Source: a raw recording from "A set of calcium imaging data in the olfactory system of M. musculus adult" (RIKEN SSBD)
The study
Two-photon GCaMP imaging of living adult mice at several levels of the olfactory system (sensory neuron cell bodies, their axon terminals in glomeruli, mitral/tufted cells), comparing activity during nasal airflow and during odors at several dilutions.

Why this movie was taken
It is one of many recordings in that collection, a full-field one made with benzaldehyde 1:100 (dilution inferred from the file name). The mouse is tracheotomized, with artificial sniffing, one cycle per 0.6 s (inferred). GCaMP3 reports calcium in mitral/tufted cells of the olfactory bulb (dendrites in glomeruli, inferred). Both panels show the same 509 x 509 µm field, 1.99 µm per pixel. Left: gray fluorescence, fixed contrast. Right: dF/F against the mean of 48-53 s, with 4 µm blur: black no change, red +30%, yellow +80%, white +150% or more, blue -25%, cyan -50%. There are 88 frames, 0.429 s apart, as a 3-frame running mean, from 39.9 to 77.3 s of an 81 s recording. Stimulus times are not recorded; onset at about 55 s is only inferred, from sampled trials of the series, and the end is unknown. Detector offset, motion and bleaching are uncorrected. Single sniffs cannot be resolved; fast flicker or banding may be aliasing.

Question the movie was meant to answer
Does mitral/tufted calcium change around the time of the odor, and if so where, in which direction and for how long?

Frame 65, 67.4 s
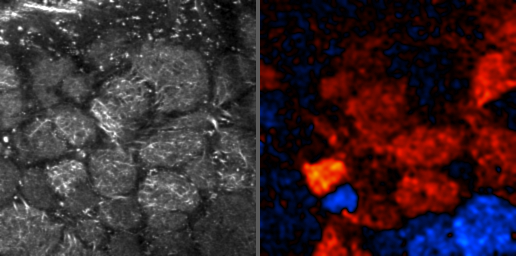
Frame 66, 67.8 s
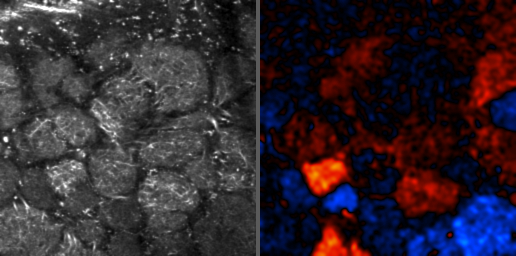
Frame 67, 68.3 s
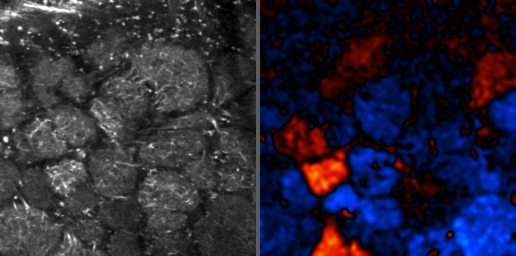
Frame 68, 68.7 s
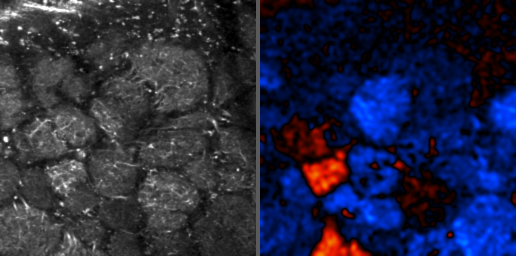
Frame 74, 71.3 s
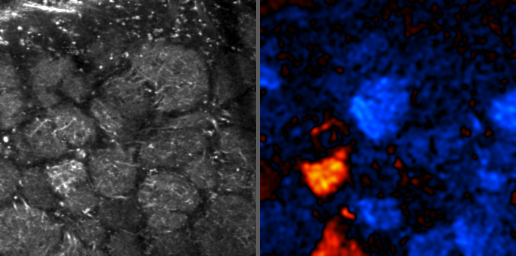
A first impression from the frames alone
One glomerulus ignores the end of the main response and then becomes more active. Seen: calcium stays near +30-40% while the right-hand oval falls from about +39% to below reference within three frames. It then climbs from about +33% to +50-55% between roughly 70 and 75 s and is still near +50% at the end. GCaMP3 decay cannot produce a second climb. Inference: candidates are persistent firing of an external tufted/mitral network, lingering odorant bound to one receptor type, or disinhibition, since the suppressed unit beneath it recovers over the same seconds. The two opposite early signals converging upward suggest a shared inhibitory source, but this is only a correlation.

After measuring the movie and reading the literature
One glomerulus stays on after odor, then climbs
When most of a mouse's smell-processing units switched off together at the apparent end of a benzaldehyde puff, one small unit stayed on in both recordings and then brightened further, but the brightening was shared with several neighbours that were recovering from suppression.

The cause of this event cannot be tested here: there is no recording of the sensory terminals, no odor measurement, no blank and only one animal.

In the mouse olfactory bulb each glomerulus gathers input from one receptor type. In this field benzaldehyde excites many glomeruli from about 55 s and suppresses a few. Near 67 s most excited ones collapse together; a right-hand oval goes from about +41% to -5% in three frames. I infer that the odor ends there. Airflow probably continues, because the expected alias of a 0.6 s sniff cycle is present before, during and after the odor in both movies.

One compact glomerulus does not follow. Of 54 segments, 9 are excited late in the odor in both movies, and only this one is still clearly raised at 68-70 s. It then climbs from 38 to 57%, and in the repeat from 44 to 64%. That is three to five times the largest change in comparable earlier windows. Raw gray intensity agrees, the image shifts by at most 0.3 px, and non-overlapping frames keep the climb, so averaging did not create it. The observation is confirmed in 2 of 2 trials of one field.

The hold is selective; the climb is not. Nine of 54 segments rise by more than 8 points over the same seconds. In absolute gray units the suppressed unit below rises more than this one, and the rise crosses their border without a step (profiles). The first reader was right that indicator decay cannot give a second rise and that the neighbour recovers in parallel. A specific inhibitory source shared by the two is not supported: detrended correlation is -0.01 and 0.36. Direct optical spill-over should have linked them at baseline too, and baseline maps separate them, but a diffuse regional signal remains possible.

My preferred account is drive that outlasts the odor in one glomerulus, with a regional recovery from inhibition or adaptation added on top. Whether that drive is odorant left in the nose or persistent bulbar firing is open. The idea that inhibition had held the unit down fits movie 4, where it sagged from 54 to 38% during odor, but not movie 6, where it did not sag.

The nearest paper opened, PMC13066794, reports long afterimages with nearly exclusive ON and OFF sets and rebound of suppressed glomeruli. PMC8059884 reports glutamate input that returns slowly after odor. What is left is one glomerulus that is on both during and after odor, with a late rise. The source paper and Patterson 2013 could not be read, so this is a reproducible new case of a known kind, of modest interest.

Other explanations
1. Peripheral alone (about 20%): residual odorant falls out of a saturating or adapting range and input to a sensitive receptor recovers. For: strongly responsive glomeruli adapt more at high concentration in glutamate input. Against: suppressed neighbours recover at the same time. Untested: terminals.
2. Regional additive signal or spill-over explains the climb (about 20%), the hold remaining real. For: the unit below rises more in absolute units, and the rise is continuous across the border. Against: direct spill-over large enough (about 60-70% of the neighbour's change) should make the two correlate at baseline and after detrending; baseline seed maps separate them and detrended correlation is -0.01 and 0.36; during odor the border is steep, about +60% to -25% over some 20 px. A diffuse slow signal from deeper tissue is not excluded.
3. Bulbar alone, self-sustained tufted/mitral firing (about 10%): persistent mitral discharge is known by title only. Not distinguishable here from rival 1.
4. Motion, focus, bleaching, running mean or display (under 3%): checks argue against.
5. Indicator decay: excluded for the climb; neighbours fall within 3-4 frames.
6. Airflow loss rather than odor end at 67 s (about 2%): alias persists.
7. Spontaneous fluctuation: unlikely, baseline changes at most 5% and it repeats.

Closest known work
Nearest opened: PMC13066794, mouse mitral/tufted glomerular calcium after odor. Same: cell class and method, suppression of ON units, rebound of suppressed units, odor-specific activity up to a minute. Differs: ON and OFF sets there are nearly mutually exclusive; here one unit is on during and after odor. Left as new: one such ON-and-after glomerulus with a late rise, in 2 trials of one animal.
PMC8059884 (opened): glutamate input with slow return after offset, slow rises during odor, concentration-dependent adaptation. It already covers the hold as a type; no second rise after offset in the passages read.
PMC4219419 (opened): mitral cells with slow rise, slow decay and occasional OFF responses to 15 s odors; cell bodies.
PMC3610170 (opened): offset responses from sniff bursts in awake mice; here sniffing is artificial.
PMC5890244 (opened): benzaldehyde is an M72 ligand; this glomerulus is not identified.
PMC6175855 (opened): light-driven M72 neuropil follows the stimulus closely.
PMC3761593 (Patterson 2013): not openable. Matsumoto 2009: seen only as a reference. Either could contain the pattern.

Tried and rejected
Motion, saturation, repeated frames: rejected. Color scale: gray agrees. Running mean: non-overlapping frames keep the climb. Direct spill-over as sole cause: baseline maps and detrended correlation argue against it, but the continuous absolute rise keeps a regional signal alive. My earlier statements that the unit's rise is as large as its neighbour's and peaks inside the unit were wrong and are withdrawn (profiles). Specific shared inhibition: not supported by fast correlations. Airflow loss: alias persists. Carry-over between trials: this unit's baseline in movie 6 is 0.94 of movie 4 (trial order and interval unknown). A first segmentation script failed on an argument name.

